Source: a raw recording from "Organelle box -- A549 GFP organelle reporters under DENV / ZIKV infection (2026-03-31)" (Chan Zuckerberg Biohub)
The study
Live A549 human lung adenocarcinoma cells, each well carrying one GFP-tagged organelle marker, were imaged in 3D every 6 h on a spinning-disk confocal under four conditions: two uninfected replicate wells, Dengue virus and Zika virus. With this marker there are 18 uninfected fields (wells A5, B5), 9 Dengue (C5) and 9 Zika (D5); fields of one well may overlap and are not independent replicates.

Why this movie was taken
It is one uninfected control field, well A5, for comparison with the infected wells; it was not chosen for any event. Left: GFP-tagged CLTA, a marker for clathrin-coated vesicles, as the archive's maximum projection, which may miss part of the cells' depth; shown at reduced size with gamma 0.7 and fixed contrast, so the brightest parts can saturate. Right: label-free phase of the same field, one plane, reconstructed from brightfield. Scale 0.352 µm per pixel. Only 4 frames, at 0, 6, 12 and 18 h after the first; cells can move, divide or detach unseen between them. No correction for bleaching, drift or focus was added. Virtual-stain nucleus and membrane channels are not shown.

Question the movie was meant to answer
Without virus, how is the CLTA signal distributed in the cells, and do it, cell shape or cell number change over 18 h?

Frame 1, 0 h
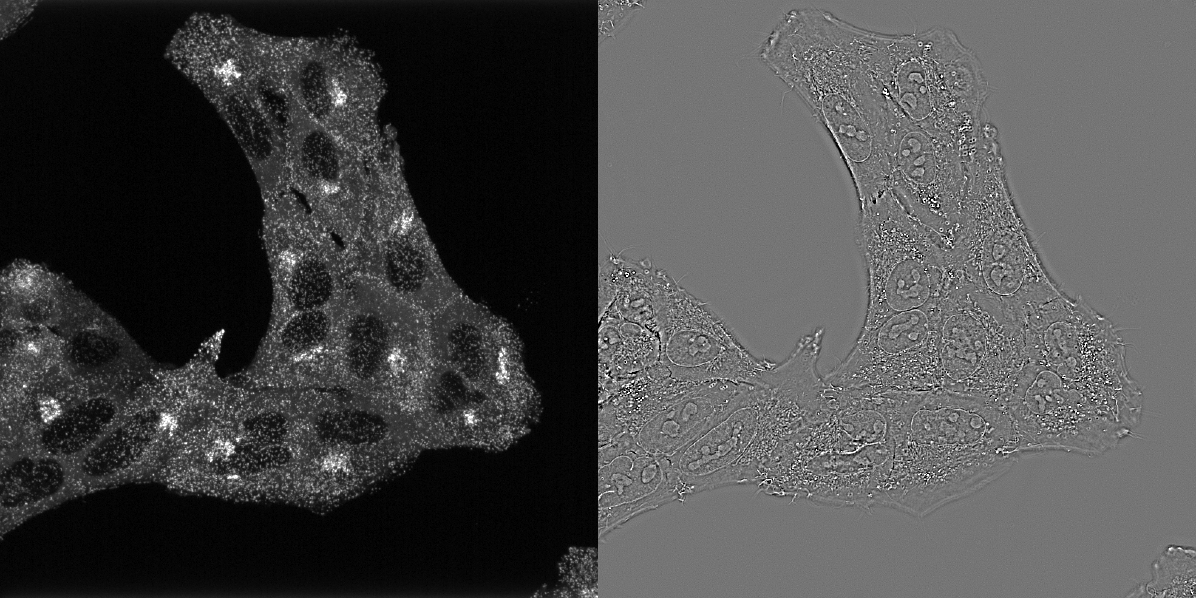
These A549 cells, an epithelial-like lung carcinoma line, are running clathrin traffic from two main places at once. CLTA is a clathrin light chain. It binds heavy chains to form triskelia, which cycle between a soluble pool and coats that bud vesicles from the plasma membrane, trans-Golgi network (TGN) and endosomes. Each cell carries many scattered CLTA puncta, probably mostly coated pits and vesicles at the surface plus some endosomal coats. Most also have a bright cluster beside the nucleus, where the TGN and recycling endosomes normally sit. The haze between puncta fits unassembled triskelia, though blur from out-of-focus coats could add to it. Nuclei exclude this pool; the dots over them probably lie on membrane above or below, collapsed by the projection.

Roughly twenty cells form a joined, branching island with open substrate around it and small slits between some neighbours. Smooth concave margins suggest edges under tension, while a short spike dense with CLTA may be a protrusion or a retracting tail. Phase shows flat cells with intact nuclei and nucleoli, and no obvious rounded mitotic or dying cell.

In other work, dengue and Zika commonly enter through clathrin-mediated endocytosis, so this field sets the baseline: whether clathrin distribution, cell shape and number drift over 18 h without virus.

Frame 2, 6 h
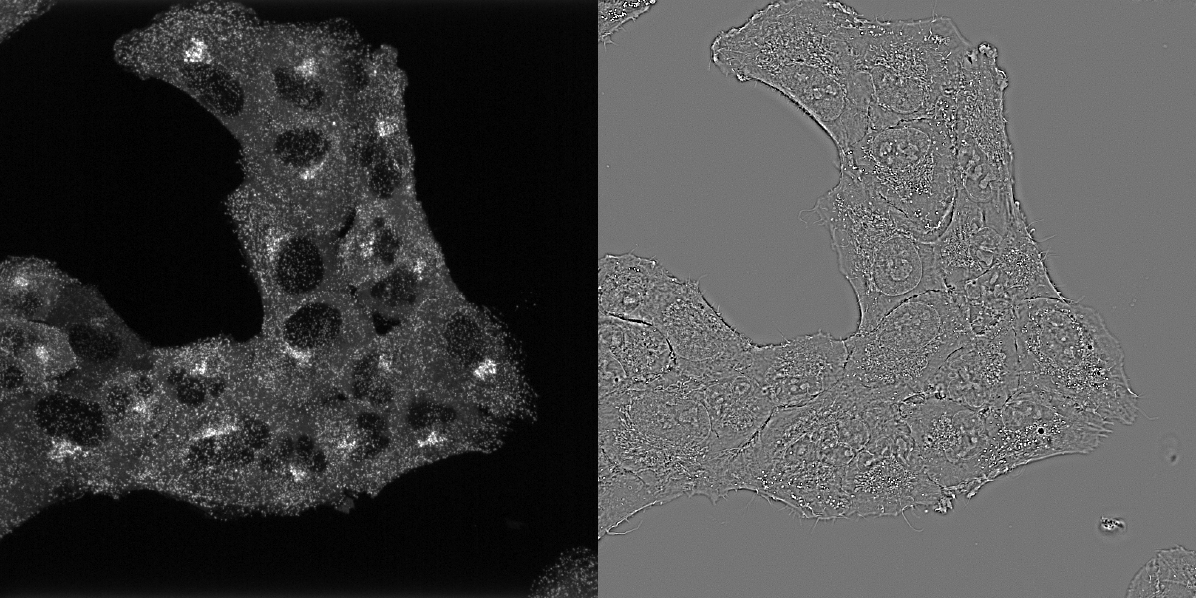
The cells have rearranged while remaining joined, and clathrin has kept its two main pools. Each well-resolved cell still combines scattered CLTA puncta with a juxtanuclear cluster, and the haze is broadly similar, so there is no clear sign of lost coats or a dispersed TGN/endosomal pool.

The island now covers about 11% more substrate. The upper cells have extended outward, and a cell on the concave margin has pushed out a ragged, puncta-rich edge, probably by actin-driven spreading. Some 45 µm away, in the floor of the same bay, the CLTA-dense spike is gone. The cells there have spread about 12 µm into the bay and meet along a broad margin, so the spike was probably retracted or absorbed by its own cell as that margin advanced. The original slits have closed or shifted and new gaps lie elsewhere, which suggests that neighbours are remodelling their contacts as they slide.

Several smaller, irregular nuclei now sit close together in the right and lower parts of the island, and the nuclear count seems slightly higher. Recent divisions could explain this, but no mitosis was captured and cells may have crossed the field edge.

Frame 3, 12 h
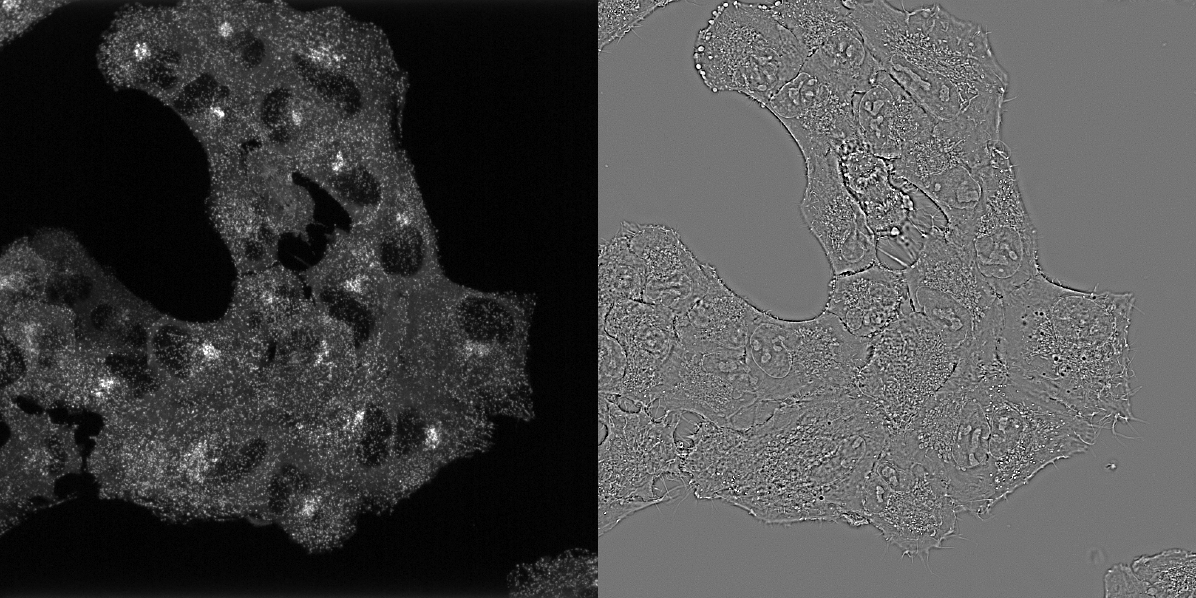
One cell in the middle of the island is probably in late division. It has drawn in from its neighbours, leaving a gap crossed by thin strands that look like retraction fibres. Phase shows an elongated, granular body, about 38 by 16 µm, with strong edges, a slight waist and small blebs at both ends. It lacks a clear nuclear void and a compact juxtanuclear CLTA cluster. Its mean CLTA resembles its neighbours', but the puncta stand out about a third less, as expected after Golgi dispersal. The long, waisted shape suits anaphase or cytokinesis better than metaphase. In other work clathrin sits on the mitotic spindle, in the cytoplasm and at coated pits (PMC7875487); here only two faint CLTA patches appear, one in each half, which could be spindle remnants or reforming Golgi. Without a chromosome marker, a stressed, retracting cell remains possible.

A second division has probably been completed beside the bay at the left. A cell with unusually weak CLTA, which had one nucleus at 6 h, has given way to two equally dim cells with a phase border between them, though a dim neighbour could have moved in.

Elsewhere, cells keep scattered puncta and mostly retain their juxtanuclear clusters. The upper arm has broadened and holds more nuclei, its outermost cell carries a row of small blebs along its free edge, a lower cell bulges outward, and a ragged gap has opened between cells at the lower left, so cell edges and contacts are still being remodelled.

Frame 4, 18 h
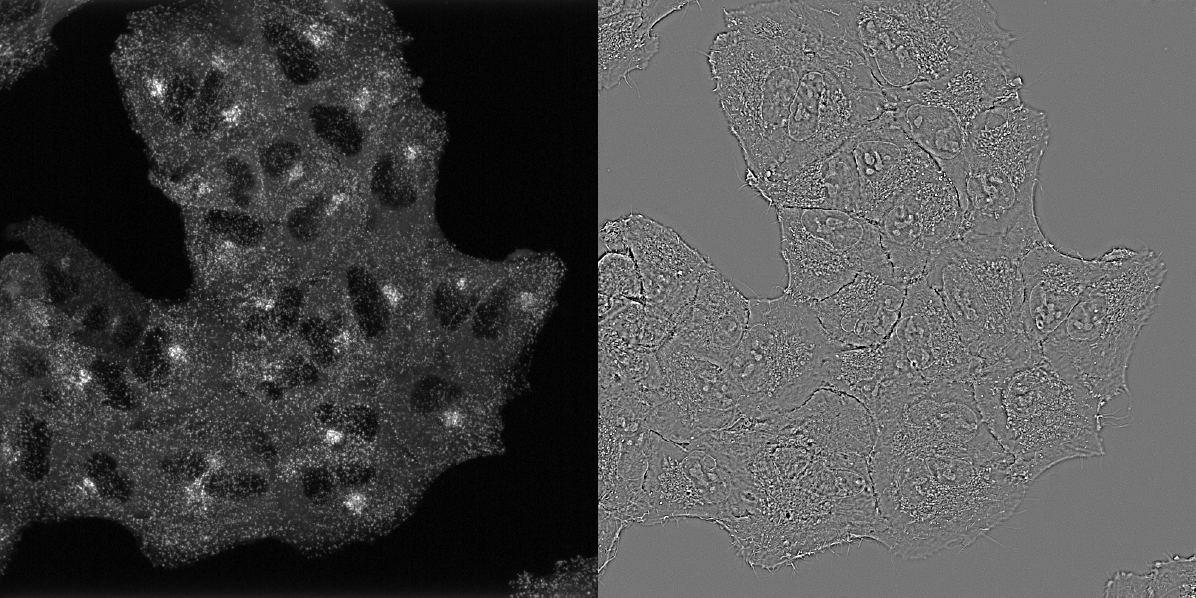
The dividing candidate has most likely finished mitosis and its daughters have respread. The gap in mid-island and the strands crossing it are gone, and flat cells now cover the site. Several modest-sized nuclei lie close together there, each with a clear void and most with a nearby CLTA cluster, as expected after envelope and Golgi/TGN reassembly. Two of them, about 24 µm apart within one shared phase outline, may be the daughters. No retracted body or debris remains, which weakens the stress explanation, although 6 h gaps prevent firm pairing.

The two dim cells at the left are now separated by a clear phase border, and each has puncta and a small cluster of its own. Both remain just under half as bright as the island average, which fits low tag expression inherited by sisters.

At the far left edge, another compact cell has diffuse CLTA and strong phase borders. It may be rounding for division, but the field edge cuts it off.

Neighbours have also sealed the lower-left gap, and the right margin has spread about 10 µm outward. Nuclei now number roughly thirty, probably through proliferation plus some migration, and the island covers about 50% more substrate than at the start, so area per nucleus has changed little. Over 18 h, then, uninfected interphase cells keep scattered puncta, at a similar density per area, with juxtanuclear clusters and haze. Mean CLTA signal has fallen by about 16% and the brightest clusters by about 18%, which could be bleaching, focus or cell thinning as readily as less clathrin.

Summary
These A549 cells maintain clathrin traffic while moving, remodelling contacts and proliferating. CLTA-containing triskelia assemble into coats and return to a soluble pool. Scattered puncta probably represent mainly surface pits, vesicles and endosomal coats, juxtanuclear clusters fit TGN and recycling endosomes, and the haze fits unassembled triskelia plus blur. At 0 h, about twenty cells form a joined island already showing all three. By 6 h, cells have spread outward, the CLTA-dense spike has gone as the bay around it filled, and gaps between neighbours have shifted. At 12 h, a mid-island cell has retracted into a long, waisted, blebbing body with thin strands, diffuse CLTA and no clear nuclear void or compact cluster, so it is probably in late division. By then a dim cell at the left has also become two dim cells, probably by dividing unseen. By 18 h, flat cells with modest-sized nuclei, most with a nearby cluster, cover the mid-island site, probably including respread daughters. The lower-left gap has closed. Nuclei are more numerous, but the island has spread in proportion. Interphase cells keep the same clathrin organisation, at slightly lower brightness.

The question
The movie answers this partly. All four frames show that uninfected interphase cells carry scattered CLTA puncta, usually a juxtanuclear cluster, and a haze excluded from nuclei. Puncta density stays near 0.21 to 0.22 per µm² of cell area. Mean CLTA signal falls by about 16% and the brightest clusters by about 18% over 18 h. Three other uninfected fields lose 11 to 18% of their mean, so a modest shared fall belongs to the baseline; bleaching, focus and cell thinning cannot be separated from less clathrin. Cell outlines change continually but most cells stay flat and joined. Nuclei rise from about 18–21 at 0 h to about 28–35 at 18 h, counted by eye, while the island grows about 50% in area (roughly 16,900 to 25,600 µm²), so area per nucleus changes little. Both counts and area include possible movement across the field edge. One field cannot establish a population average, and 6 h sampling cannot show coat dynamics.

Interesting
1. At 12 h, the probable dividing cell combines diffuse CLTA with two faint patches, one in each half. In another uninfected field a rounded, metaphase-like cell has bright CLTA fibres at its centre, as expected for clathrin on the spindle; this cell lacks them, so it is probably past metaphase. Confidence is moderate for late division and low for what the patches are. Chromosome, tubulin and Golgi labels, with imaging every few minutes, would test this.

2. A dim cell at the left of the island has one nucleus at 0 and 6 h and is replaced by two dim cells at 12 and 18 h, always just under half the island's mean CLTA. Dimness kept through a probable division fits inherited low expression of tagged CLTA better than a cell lying out of focus. Confidence is moderate, because a dim neighbour could have moved in. Staining total clathrin heavy chain and measuring transferrin uptake would separate low tag expression from reduced coat assembly.

3. Gaps open and close between neighbours (0 to 18 h), and the largest in mid-island, at 12 h, borders the probable dividing cell. Rounding may pull on weak junctions, while others could reflect migration. Confidence is moderate for remodelling and low for cause. E-cadherin imaging with myosin inhibition would test tension, and dynamin inhibition would test whether endocytosis contributes.

